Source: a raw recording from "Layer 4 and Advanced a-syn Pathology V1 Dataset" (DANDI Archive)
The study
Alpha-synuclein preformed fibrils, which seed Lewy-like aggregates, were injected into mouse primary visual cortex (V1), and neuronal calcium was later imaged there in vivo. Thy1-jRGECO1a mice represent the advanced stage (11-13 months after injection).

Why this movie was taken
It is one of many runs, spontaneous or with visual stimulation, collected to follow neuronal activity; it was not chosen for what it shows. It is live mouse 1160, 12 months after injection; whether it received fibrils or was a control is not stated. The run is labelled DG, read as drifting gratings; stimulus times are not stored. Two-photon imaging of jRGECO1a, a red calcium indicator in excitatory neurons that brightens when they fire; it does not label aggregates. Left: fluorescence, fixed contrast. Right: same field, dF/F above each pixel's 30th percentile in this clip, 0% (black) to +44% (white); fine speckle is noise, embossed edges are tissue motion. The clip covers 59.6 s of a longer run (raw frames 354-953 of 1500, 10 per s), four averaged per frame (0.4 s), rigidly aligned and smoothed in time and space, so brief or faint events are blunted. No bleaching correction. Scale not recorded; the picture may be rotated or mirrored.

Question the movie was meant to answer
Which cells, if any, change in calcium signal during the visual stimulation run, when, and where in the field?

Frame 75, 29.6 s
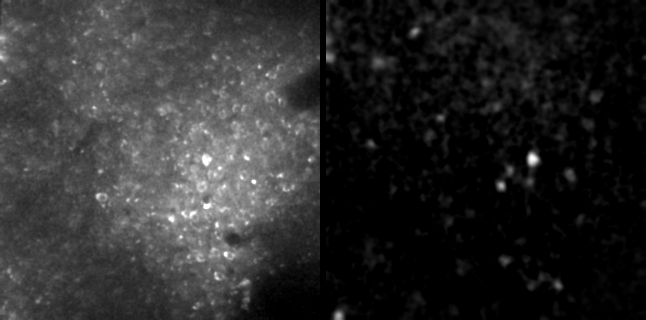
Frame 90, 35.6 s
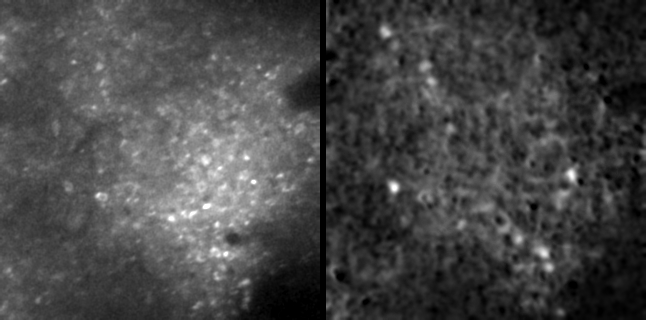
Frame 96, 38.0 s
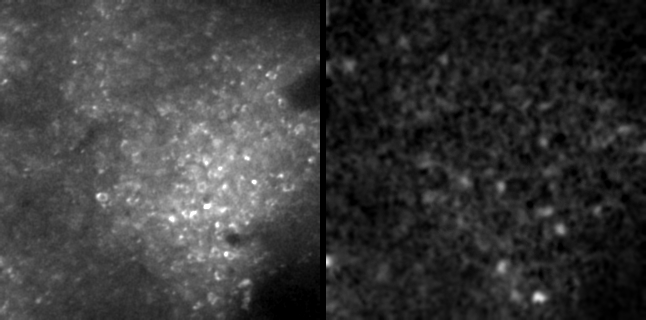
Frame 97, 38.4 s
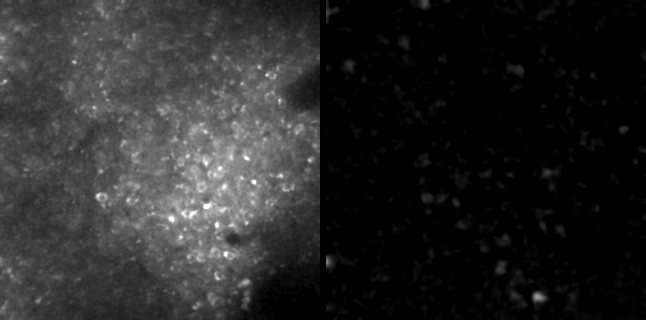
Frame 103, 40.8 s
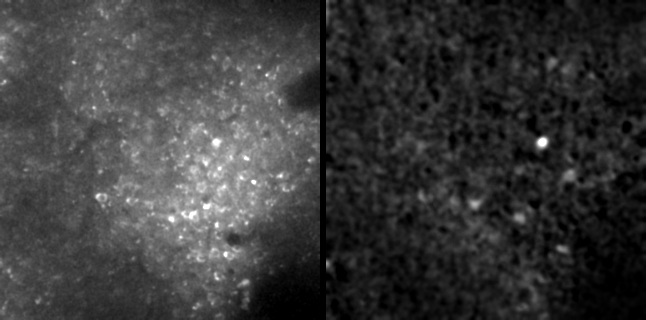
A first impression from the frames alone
One neuron responds in three successive steps of about 4 s, then its immediate neighbour becomes the active one. By eye, one soma lights at 29.2-29.6, 33.6-34.0 and 37.2-38.0 s, about 4 s apart. This matches the field-wide periodicity in the summary, but here in a single cell. From 43.2 s the active spot lies slightly lower and to the left, and that position fires again at 56.0 and 59.2-59.6 s. The first position is still used at 37.2-38.0 s, after the 35.6 s movement, and the upper-middle neuron stays in place between 16.8 and 50.8 s, so slow drift is an unlikely cause. Two neighbours with different preferences, or a change in which cell responds, would both be informative.

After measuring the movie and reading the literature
Two touching brain cells fire at different times
Two touching nerve cells in a mouse's visual brain area flash at different times during one minute, one mainly earlier and the other mainly later, and in this movie such an order is no commoner between neighbours than chance predicts.

What cannot be tested comes first: stimulus times, directions and most of the run are missing, so neither tuning nor stimulus locking can be shown. In this movie the ordering test came out against a special hand-over.

Two neighbouring spots were said to take turns: one firing in three steps 4 s apart, then its neighbour taking over. The two positions are real. All 8 measured events, 5 at A and 3 at B, fall at their own place, about 7-9 px apart, with or without registration. Blind factorisation finds the same two bodies, their traces are uncorrelated (r=0.03), motion is below half a pixel, and quiet images match. One control warns against single comparisons: a planted fixed spot appeared to jump 6.5 px or more at 4 of 40 sites. A's bright core is small and may be partly puncta or a process, since lysosomal accumulation of this indicator is documented.

The sequence is less tidy than described. The A position fired at 3.6 s, although that event is centred 2 px aside, and weakly near 20.6 s; it may rise again at 53.6 s. The middle step is small. A's 0.25 Hz power is not significant and B has none. The field does pulse near 0.25 Hz here, in the second grating run of this mouse and in mouse 1215; mouse 1222 does not show it, and the spontaneous run of this mouse peaks at 0.235 Hz. Cells with two successive 4 s gaps number 3 of 65 (p=0.067); two other grating runs exceed chance, but so does one spontaneous run.

In this movie one-then-the-other order occurs in 5 of 23 neighbour pairs, 5.3 expected. Against my reading, the six movies pooled give 32 of 102, 23.0 expected (p=0.026). The excess lies in mouse 1215, which has a large burst and up to 8 px of motion; whether these cause it is untested.

The clip is 600 of 1500 raw frames, so the cut itself could create a hand-over: A's later and B's earlier activity is unseen. Averaging and smoothing blunt timing but would not make two fixed positions.

The best account, an inference, is two adjacent neurons with different preferences or plain variability. Mixed preferences among neighbours in mouse V1 are the nearest known result (PMC5078743), with trial-to-trial variability also established (PMC7018721). Nothing beyond an example pair is new. The record does not mention it and no source paper was found. Injection status is unknown, so nothing here bears on synuclein pathology.

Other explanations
1. One cell displaced by motion, focus or processing: about 5%. For: a planted fixed soma seemed to move 6.5 px or more at 4 of 40 sites between two single events; only rigid shifts were tested, and focus on one plane. Against: 8 of 8 events fall at two consistent places, shifts within about 0.45 px, quiet images stable, A's resting spot visible while B is lit.
2. Lasting change in which neuron responds (adaptation or drift): about 5%. For: three A events precede three B events; neighbour ordering pooled over movies is above chance (p=0.026). Against: 5 of 23 against 5.3 expected in this movie; A may rise at 53.6 s; the clip ends while B is rising.
3. Competition between neighbours: about 2%. Correlation is near zero (0.03), not negative; a causal test cannot be run.
4. Different phases of a shared 4 s stimulus: a form of the main explanation, untested. A's late peaks lie +1.2, -2.0 and +1.6 s from the nearest field peak, B's 43.6 and 56.0 s events -0.4 and -0.8 s; A's earlier events do not keep A's phase.
5. A is partly a process or bright puncta at a cell edge: about 25%, as a modifier. For: small bright spots, the shifted 3.6 s centroid, reported lysosomal accumulation in these lines. Against: the frame 94-96 footprint extends downward like a soma.
6. Field-wide brightness swings: rejected as cause of the events, which survive division by the surround.

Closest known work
Nearest: PMC5078743 (opened in passages): neurons with different preferred orientations are mixed salt-and-pepper in mouse V1, with weak vertical clustering. Same: neighbouring cells that respond differently. Differs: known stimuli, tuning measured, no turnover claim. Nothing tested here is left as new beyond it: only one more example pair, without stimulus identity, in a mouse of unknown injection status.
PMC7018721 (opened in passages): V1 responses vary from trial to trial, and cells with overlapping representation are active on different trials. Differs: natural images, known trials.
PMC5519560 (opened in passages): neuropil follows gratings more reliably than nearby somata. Differs: other indicators, known timing.
PMC6181368 (opened in passages): Thy1-jRGECO1a V1 responses to gratings and lysosomal accumulation; no neighbour comparison in the passages read.
PMC8643497 (opened in passages): striatal fibril seeding raises activity and synchrony in somatosensory cortex; not about neighbouring pairs.

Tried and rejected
Tests the claim needs. Run: footprint separation, motion and focus (4, 16), planted spot (32; 4 of 40 false jumps), ordering null (31; main p=0.63), 4 s runs (31; main p=0.067), 0.25 Hz power (15; A p=0.08, B p=0.88). Cannot be run: stimulus locking and tuning (no times), unsmoothed factorisation and the full run (not supplied), the same cells in another run (field match failed).

The first cell detector missed A, so its pair and interval counts were dropped; its event-phase values (main R 0.23 at 0.25 Hz) are weak and come from the same detector. Checks counted ordered pairs, so each pair entered twice, and their uniform null ignored shared activity; a check replaces them. My first draft said neighbour ordering is no commoner than in distant pairs: that holds for the main movie, not for the pool.

4 s runs with a check's null: main 3 of 65 (p=0.067), 1160 b 4 of 38 (0 of 300 null draws reached it), 1222 8 of 90 (0 of 300), 1215 1 of 54 (p=0.86), spontaneous 1160 0 of 37 (p=1.0), spontaneous 1232 2 of 32 (p=0.023). Two grating runs support a 4 s rhythm in some cells; one spontaneous run also does, so stimulus locking is not shown. The earlier uniform null gave p=0.03 to 0.17 for the main movie depending on settings.

Excerpting and smoothing: the clip is 600 of 1500 raw frames, so A's later and B's earlier activity is unseen and an apparent hand-over could come from the cut. Averaging four frames and 1-2-1 smoothing blur times to roughly 1 s and can make 4 s gaps look more regular; they would not split one cell into two fixed places.

